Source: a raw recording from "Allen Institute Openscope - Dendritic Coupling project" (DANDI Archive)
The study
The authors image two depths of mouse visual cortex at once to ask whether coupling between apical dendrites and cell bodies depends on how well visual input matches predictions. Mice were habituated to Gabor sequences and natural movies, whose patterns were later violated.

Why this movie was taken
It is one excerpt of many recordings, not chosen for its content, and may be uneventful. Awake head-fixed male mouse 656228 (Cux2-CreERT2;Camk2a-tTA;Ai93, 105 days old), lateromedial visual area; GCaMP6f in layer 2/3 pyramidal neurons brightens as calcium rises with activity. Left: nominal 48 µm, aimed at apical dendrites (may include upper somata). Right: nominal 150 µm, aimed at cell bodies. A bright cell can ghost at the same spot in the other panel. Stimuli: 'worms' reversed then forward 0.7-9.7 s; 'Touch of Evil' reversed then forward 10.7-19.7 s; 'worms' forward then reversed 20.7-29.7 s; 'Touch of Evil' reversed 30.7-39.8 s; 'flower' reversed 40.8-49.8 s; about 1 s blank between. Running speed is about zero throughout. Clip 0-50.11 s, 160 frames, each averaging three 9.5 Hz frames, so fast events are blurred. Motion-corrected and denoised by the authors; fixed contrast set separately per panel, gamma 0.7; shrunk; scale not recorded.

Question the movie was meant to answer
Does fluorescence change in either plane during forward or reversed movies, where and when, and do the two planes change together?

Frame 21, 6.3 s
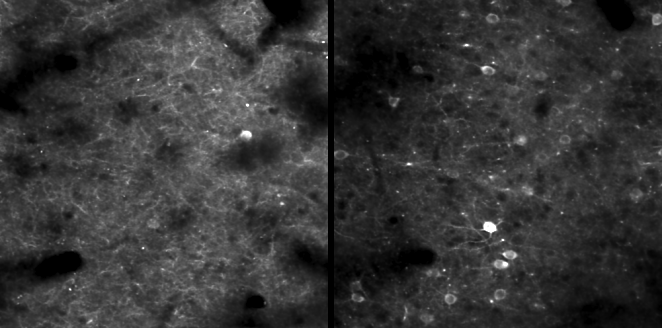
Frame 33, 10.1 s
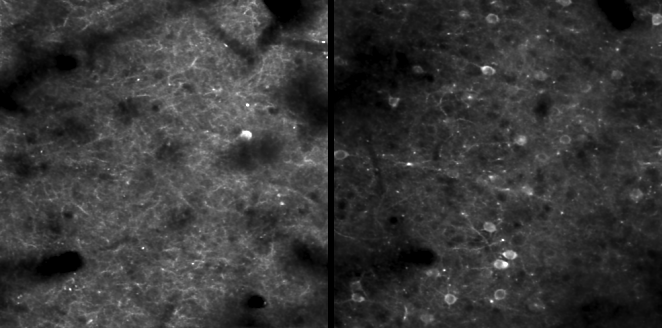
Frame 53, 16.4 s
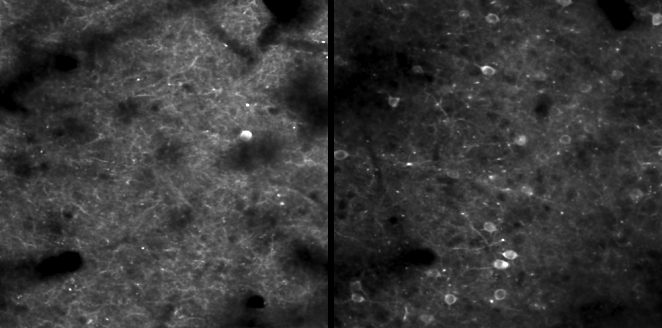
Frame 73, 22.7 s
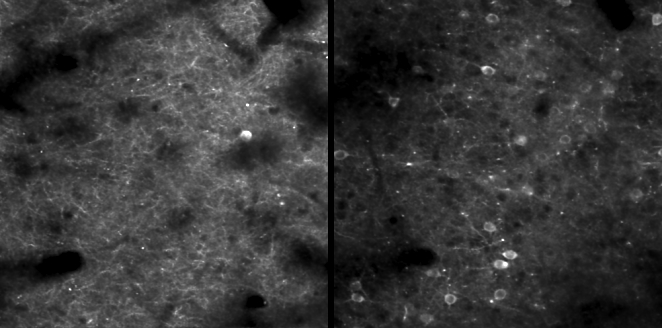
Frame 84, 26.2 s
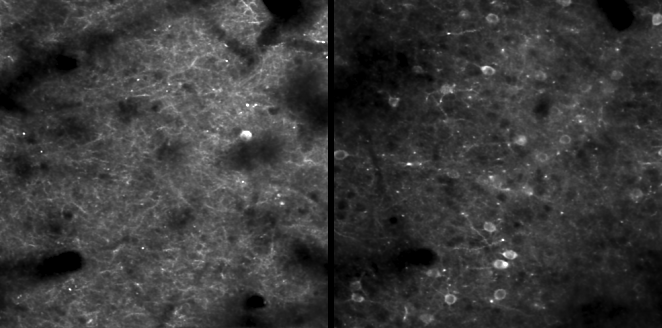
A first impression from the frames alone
One neuron fires three times with graded dendritic spread, and shallow branches join strongly only once. Seen: the same soma and deep segments light at 4.1 and 47.9 s to a similar level. The shallow branches are weak or dark at 4.1 s and about four times stronger overall at 47.9 s (notes). At 45.4-45.7 s the soma rises to about a third of its later peak, its deep dendrites far less in proportion, and the tuft stays mostly dark. Known: back-propagation into tufts can fail, and tuft input can amplify it. Inference: tuft recruitment in this cell may switch on steeply and depend on state or input as well as somatic calcium. Other cells could supply the extra branches; one deep punctum at 47.9 s was absent at 4.1 s.

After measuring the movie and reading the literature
Same neuron fires twice; upper branches differ
In one mouse visual-cortex neuron, two calcium responses of equal size in the cell body and nearby dendrites were joined by very different responses in its presumed upper branches, faint in most of them the first time and strong in all of them the second, and the same upper branches lit with that cell body in a recording made three days earlier.

Limits first: this is one neuron with one amplitude-matched pair of events. No z-stack, full session or spike recording was available, so anatomy, bimodality, stimulus dependence and mechanism are untested.

What is seen. A layer 2/3 neuron in the deep plane gives two large calcium events, at 4.1 and 47.9-48.2 s. Somatic peaks are 454 and 461 raw units and integrals agree within 4%. Deep-plane dendrites light in the same pattern (r 0.92) at 94% pooled amplitude, although single segments vary from 0.63 to 1.78. Shallow branches reach only 19% of their later total in the first event: one branch 77%, two 31-43%, one 13%, six 4-8%. Those six are faint rather than silent, since pooled they exceed every comparison window. A third, small event puts 30% of the signal in the soma and 3% in the deep dendrites; its six-branch average, 18.7, is no smaller than in event 1, which argues against a simple switch. Focus, movement and crosstalk do not explain the difference. Frame averaging and shrinking cannot, because integrals match and both events were treated alike; the authors' denoising could understate faint signals, and raw frames were not available.

Whose branches are they? In the same field three days earlier, the soma's only clear transient coincides with all nine measurable shallow branches, including the six. Zero lag gives the best of 160 circular shifts in both movies. The six branches light strongly in two events in all, both with this soma, the only deep cell body active both times. Ownership is therefore likely, but no trunk was traced and a co-firing partner outside both planes remains possible.

What is inferred. Distal-tuft calcium in this cell differed about five-fold at matched somatic calcium. A faster burst, coincident tuft input, reduced inhibition or variable back-propagation could each do it. The first reader's 'steep switch' is not supported, and dependence on the reversed movie is not needed, since strong recruitment also occurred during regular Gabor sequences.

What is known. Branch-specific weakness of back-propagation that bursts can overcome is reported in L2/3 cells, somatic events that attenuate before the tuft in awake V1 L5 cells, and trial-to-trial flickering in tuft branches. The related OpenScope paper did not image soma and tuft of one neuron, and no paper on this dataset was found. Left as new is a natural, amplitude-matched pair in an awake animal with the branch set found again on another day: a good example of a known kind, and a well-defined cell to follow through the full session.

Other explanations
1. A second neuron supplies the extra branches. For: no traced trunk; the deep object at (150,203) peaks at f153 (319) and (177,255) was brighter in event 2 than event 1 (764 against 464). Against: (150,203) reaches 126 at f48 with the six branches at 1, and neither object fires with the arbor at P102. A co-firing partner with its soma outside both planes is not excluded. About 0.08.
2. Faster burst at similar spike count in event 2, calcium summing supralinearly in the tuft. For: physiology in print. Not testable at 3.2 averaged frames/s. About 0.35, as a mechanism within the main explanation.
3. Coincident tuft input or dendritic spike in event 2. Untested. About 0.35.
4. Reduced inhibition or random propagation failure. Untested. About 0.15.
5. Processing: three-frame averaging can hide spike timing and shift peaks by a frame, but event integrals also match, so it cannot make a 5-fold shallow difference. Shrinking blurs both events equally. The authors' denoising, applied before we saw the data, could suppress weak brief signals, so 'faint' may be understated; it cannot easily erase 200-unit signals in one event only, but raw frames were not available to check. The 50 s excerpt limits N. About 0.05.
6. Z shift, crosstalk, display scaling: under 0.03.
7. Somatic indicator saturation hiding a larger event 2: display not clipped; not excluded. About 0.1.
These overlap: 2-4 are mechanisms inside the main explanation, the others compete with it.

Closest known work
Nearest opened: PMC8979587. In mouse L2/3 pyramidal cells, back-propagating spikes fail to evoke calcium in particular branches but not sisters; most such branches respond to bursts of five, and glutamate can restore influx. Same: cell class, branch-specific weakness that can be overcome. Differs: evoked spikes, not natural events in awake mice.
PMC6974354 (opened): awake V1 L5; about 40% of somatic events attenuate with distance and amplitude before the tuft. Differs: L5, and attenuation depends on amplitude, whereas here somatic amplitudes match.
PMC6821494 (opened): L2/3 and L5 in behaving mice; most dendritic events are global, local amplitude modulation not precluded. Differs: motor cortex, contiguous dendrite.
PMC13050696 (opened): review of tuft bAP 'flickering', failures in 57 of 127 neurons as the review counts them (it prints this as 37%). Differs: evoked spikes.
PMC6740370 (Waters 2003; could not be opened; title only): supralinear tuft calcium in L2/3 in vitro and in vivo; a close precedent, unread.
PMC12929537 (abstract only): human L2/3 bAP calcium profile.
Left as new: one natural amplitude-matched pair in an awake animal, with the branch set re-identified on another day.

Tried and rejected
Z change: none found in the shallow plane. Crosstalk: insufficient. 'Six branches dark in event 1': withdrawn; pooled they are faint at 6% of event 2, above all comparison windows. Second partial event at P102 f84-85: (281,274) reached 0.82 of its f6-7 value, but a bright neighbouring soma was active and arbor correlation was only 0.17-0.18; not counted. Deep-dendrite masks moved to P102 do not follow the soma, so deep dendrites cannot be compared across days. Search for other cells with variable arbors could not separate overlapping cells and was truncated. First P102 registration failed on a software argument, redone.

